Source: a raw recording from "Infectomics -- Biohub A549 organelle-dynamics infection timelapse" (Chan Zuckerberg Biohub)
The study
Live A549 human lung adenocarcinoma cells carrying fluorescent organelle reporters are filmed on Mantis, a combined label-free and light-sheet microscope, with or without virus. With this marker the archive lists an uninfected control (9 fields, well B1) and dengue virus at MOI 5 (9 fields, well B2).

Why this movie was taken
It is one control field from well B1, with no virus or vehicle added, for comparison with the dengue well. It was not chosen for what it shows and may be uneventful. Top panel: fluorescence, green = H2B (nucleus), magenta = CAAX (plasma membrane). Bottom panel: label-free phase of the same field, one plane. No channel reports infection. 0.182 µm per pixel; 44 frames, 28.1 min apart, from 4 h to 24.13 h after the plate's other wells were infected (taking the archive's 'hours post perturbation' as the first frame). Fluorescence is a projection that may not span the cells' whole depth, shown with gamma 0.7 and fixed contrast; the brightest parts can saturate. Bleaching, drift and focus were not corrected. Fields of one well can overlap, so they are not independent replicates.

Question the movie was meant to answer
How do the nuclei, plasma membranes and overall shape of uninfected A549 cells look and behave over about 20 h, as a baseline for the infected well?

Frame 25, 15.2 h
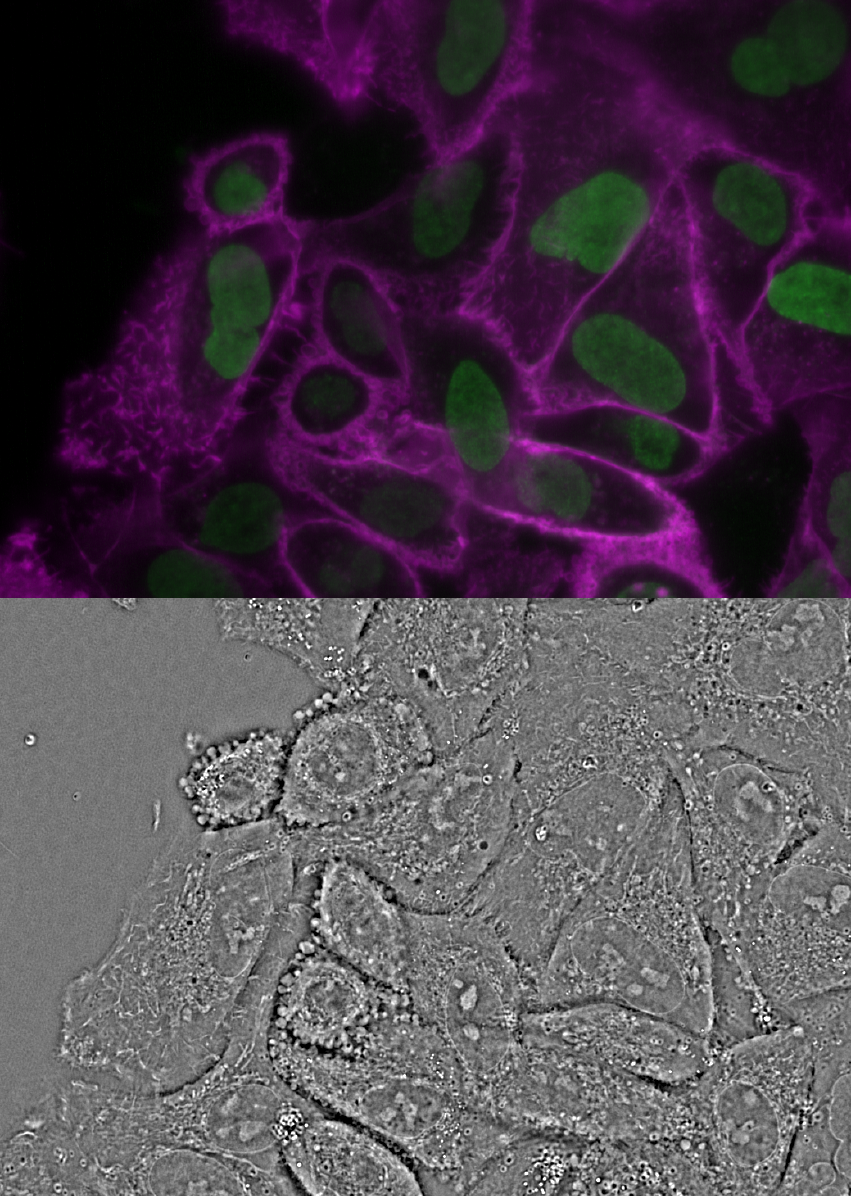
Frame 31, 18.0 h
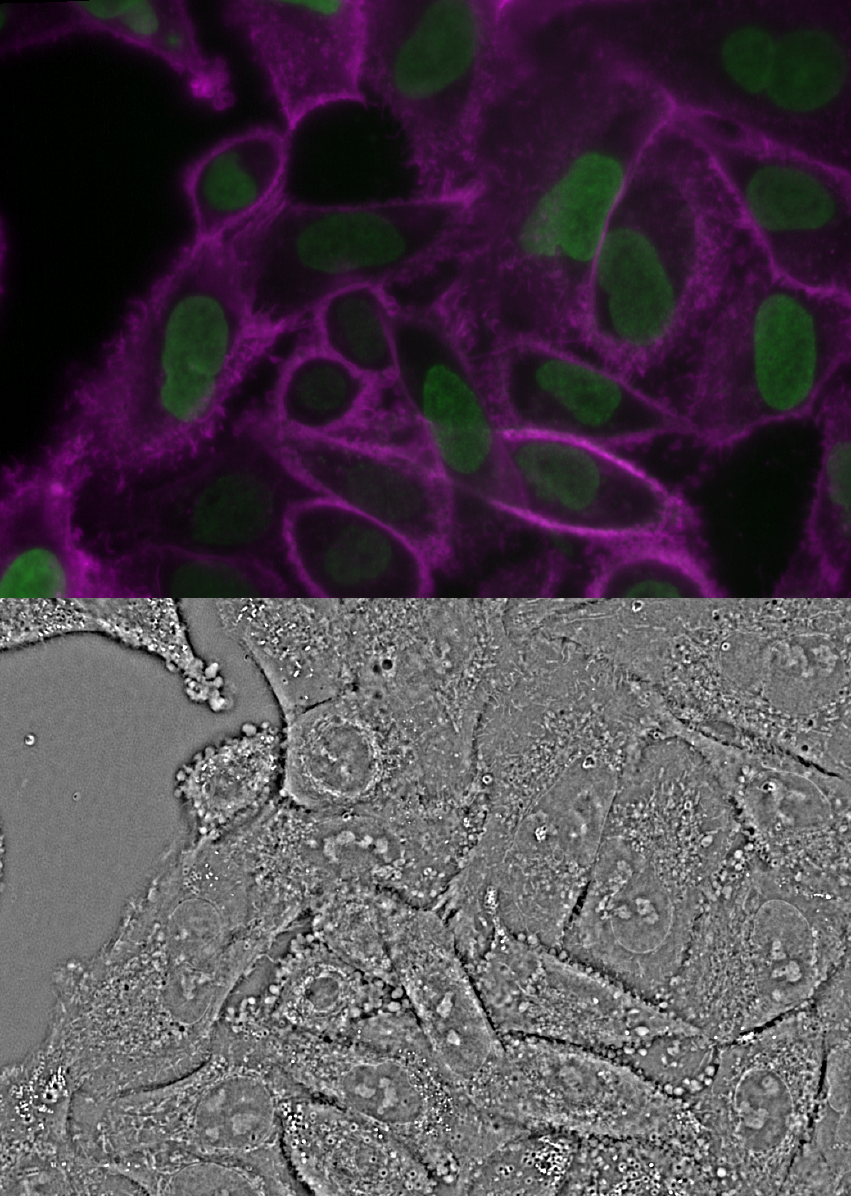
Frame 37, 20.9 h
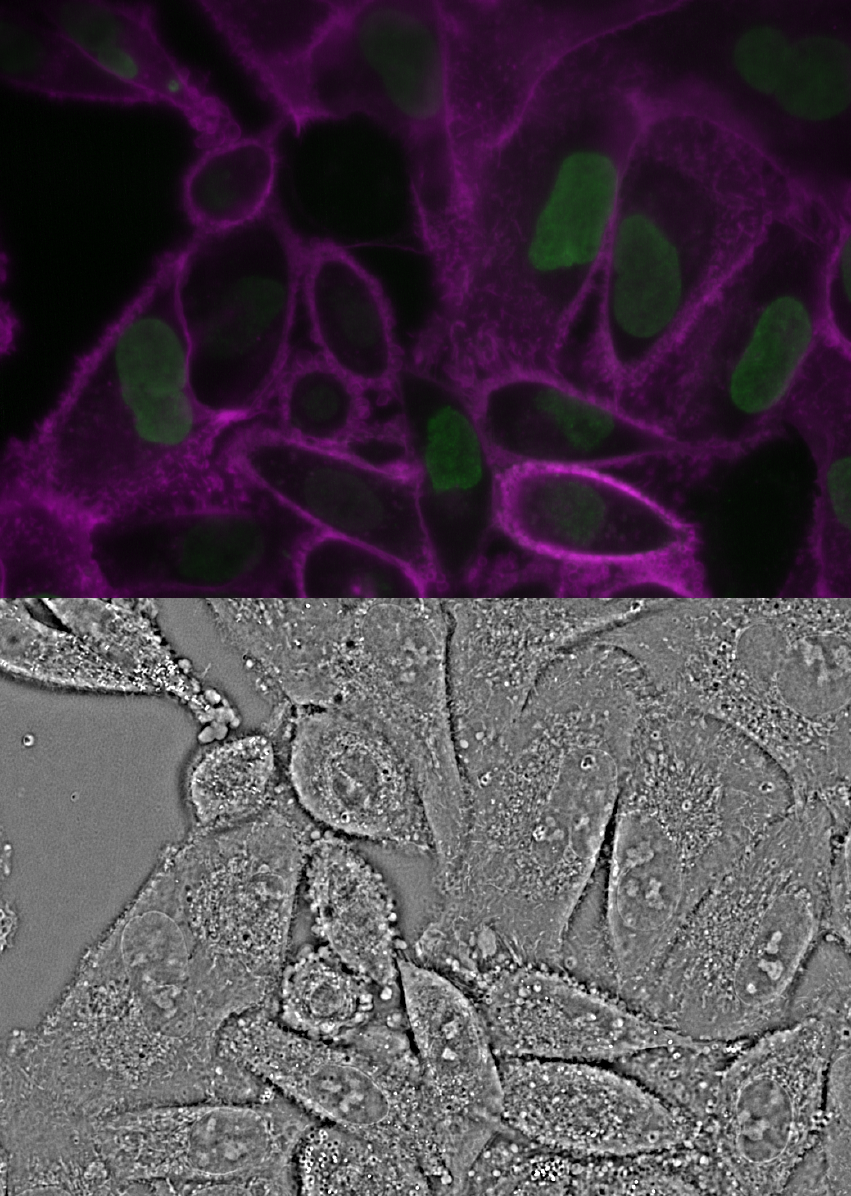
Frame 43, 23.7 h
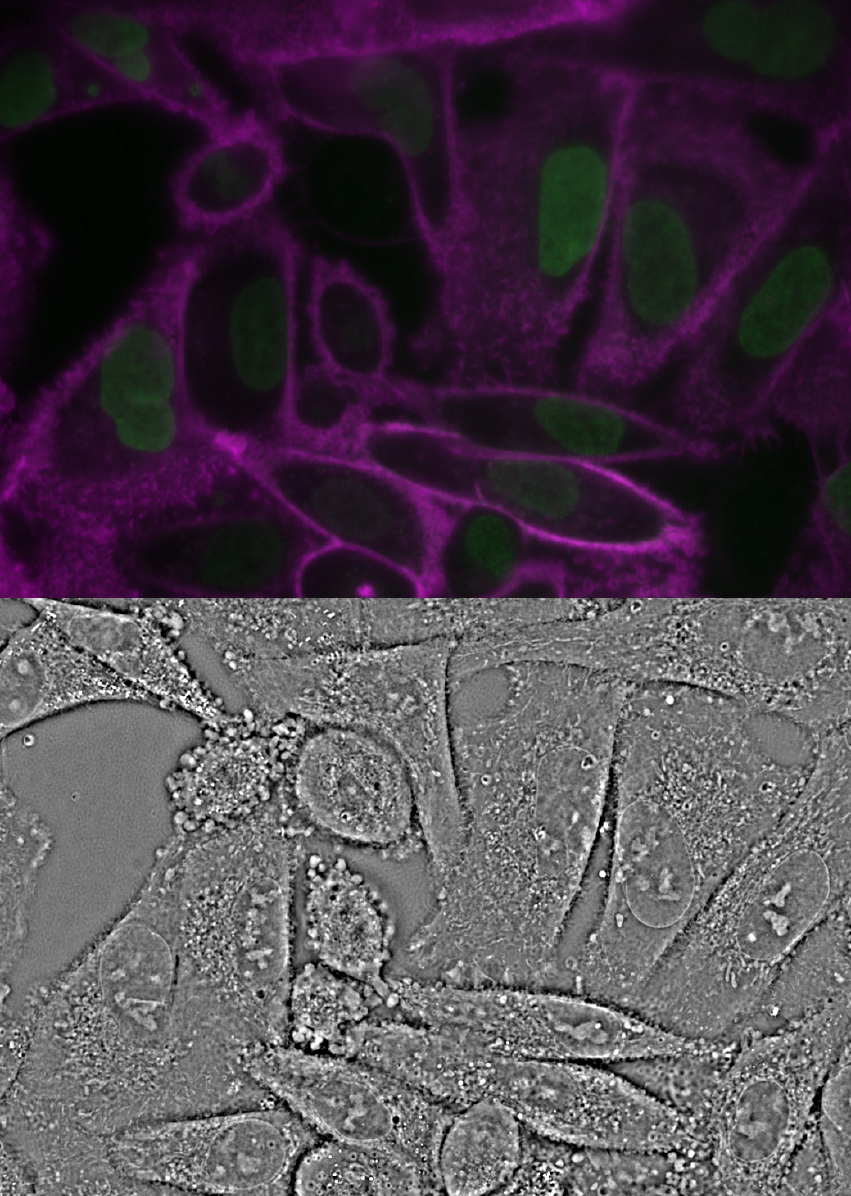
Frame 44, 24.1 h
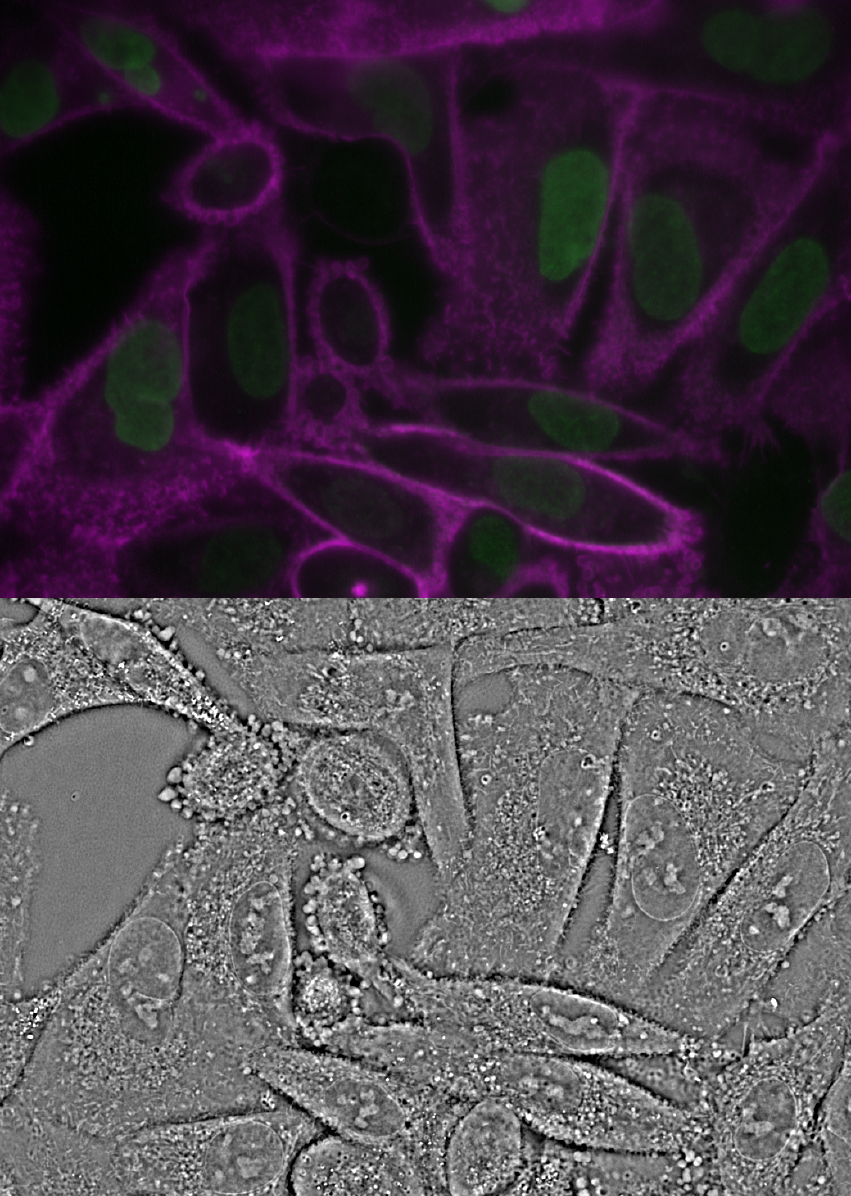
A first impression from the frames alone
The small edge cell alternates between blebbed and smooth states with a late spacing of about 2 h. In the displayed phase frames the cell is blebbed at 14.8-15.7, 17.6-18.0, 19.9, 21.8-22.3 and 23.7-24.1 h. It is smooth or spindle-shaped at 16.6-17.1, 18.5-19.4, 20.4-20.9 and 22.7-23.2 h. Successive blebbing bouts are therefore roughly 2-2.6 h apart, more regular than the notes' 'on and off'. Blebs normally form and retract within minutes, so an hours-long switch between states would need a slower control of RhoA/myosin activity, membrane-cortex attachment or adhesion. Touch from the newcomer's tip might time the later bouts, but it cannot explain those before it arrived. Regularity rests on only about five bouts sampled every 28 min, so chance or aliasing is a serious alternative.

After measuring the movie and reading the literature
Edge cell blebs on and off, no shown rhythm
One small, loosely attached, uninfected lung cancer cell repeatedly switched between a bubbling and a smooth surface, but the apparent two-hour rhythm cannot be told from chance with pictures taken only every 28 minutes.

What cannot be tested comes first. Pictures are 28 minutes apart, no reporter shows contractility or adhesion, and the claim rests on one cell with six late bouts. The rhythm tests that could be run did not support it.

The switching is real in this cell. Its surface is clean at 13.4 h, blebbed at 13.8 h, clean at 14.3 h and blebbed at 14.8 h. Rescoring shuffled, rotated, unlabelled crops gave the same state in all 42 unambiguous frames, though by the same scorer. The membrane reporter shows a scalloped or thick rim in 10 of 12 late blebbed frames and a clearly thin one in 7 of 12 late smooth frames. An edge-texture score agrees in 21 of 24 late frames. The phase image is a single plane and the fluorescence a projection that may miss part of the cell, so blebs above or below could be missed; but the two channels mostly agree and field contrast does not follow the bouts (r -0.08). Projection or focus is therefore unlikely to create the switching. Excerpting did shape the claim: the short bout at 13.8 h falls just outside the chosen window.

The regularity is not supported. Onsets are 0.9, 2.8, 2.3, 1.9 and 1.9 h apart. Spacing this even arises by shuffling in 56% of trials, or 20% if the first bout is dropped. Some tests of the eye score come near significance (p 0.066-0.10), but the continuous score gives p 0.8, and its thresholded version gives different intervals. The test usually detects a strict rhythm (76-91%) but a 20% jittered one only 30% of the time. Late states switch as often as randomly ordered frames (p 0.42), so an hours-long control is not demonstrated there. Only the earlier smooth stretch, 7.7-13.4 h, is clearly long.

Triggers remain open. Blebbed frames were not measurably rounder or smaller (p 0.37 and 0.24), against my own expectation. Blebbing did not track the newcomer's touch: 4 of 8 contact frames and 2 of 5 others, with imperfect gap measurement. Two neighbours follow other schedules. One control cell elsewhere in the well also goes on and off irregularly, partly hidden.

The nearest paper opened describes zebrafish cells alternating bleb-enriched and actin-rich phases with random durations of minutes; blebbing that ends on attachment is known in freshly plated cells. What is left as new is one instance of recurrent bouts in an A549 cell. The record is silent on it. The best reading is irregular blebbing without a clock; its mechanism is inferred, not seen.

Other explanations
1. Noisy or strict slow oscillator near 2 h (about 8%). For: intervals of 1.9-2.8 h in the last four; p 0.066-0.10 in some eye-score tests. Against: window chosen after looking, the 13.8 h bout, continuous score p 0.8. Power at 20% jitter is only 30%.
2. Faster rhythm aliased by sampling (about 10%). For: one-frame bouts at 22 and 35, order like independent draws. Cannot be tested here.
3. Bouts driven by the newcomer's tip (about 6% as sole cause). For: contact with blebbing at 39-40 and 43-44, tip withdrawn with a smooth cell at 41. Against: bouts at 1-8 and 22-27 before it arrived; smooth at 37-38 when touching or nearly so. Measured contact: blebbed in 4 of 8 zero-gap frames and 2 of 5 frames with a gap, Fisher p 1.0; small, and the zero gaps at 34 and 36 are doubtful because phase and CAAX show a gap there.
4. Environment, illumination or focus (about 4%). Against: unsynchronised neighbours, score against field contrast r -0.08, CAAX largely agrees. General light stress as background is not excluded.
5. Apoptosis (about 2%). Against: repeated recovery for 20 h; no death marker.

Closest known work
Nearest, PMC5010735 (opened): zebrafish mesendoderm cells alternate actin-rich runs with bleb-enriched tumbles, with exponentially distributed phase times. Same: spontaneous repeated alternation in single cells. Differs: 3-5 min phases, migrating embryo cells. Left as new: only the instance, one rounded A549 cell with bouts seen at 28 min sampling.
PMC6414319 (opened): dynamic blebbing of freshly plated stem cells, and 10-30% of other cell types, ends on attachment and spreading. Differs: one early bout, no recurrence in the passages read.
PMC3989058 (review, passages opened): contractility, actin polymerization and adhesiveness set protrusion type; Walker cells switch instantly with substrate adhesion. Differs: environment-driven.
PMC10778383 (opened): reversible drug-induced blebbing in some HT1080 cells. Differs: not spontaneous bouts.
PMC4749172 (opened): weakly adherent, spontaneously blebbing Walker cells. Differs: a selected subline, no bouts described in the passages read.
PMC4328143 (abstract only, a check, not opened): stochastic switch to stable-bleb cells. Differs: polarized migrating form.

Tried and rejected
First phase outline segmentation failed after frame 28 (newcomer in the background box) and gave AUC 0.41 and 0.60; discarded. CAAX outline roughness (AUC 0.73-0.75) and phase edge maximum (0.74-0.76) were weaker than edge texture. Rounding as the gate: tested, not supported. Newcomer contact: tested, no association. Neighbour synchrony (by eye) and field contrast: not supported. The automatic score was not applied to cells in other movies.

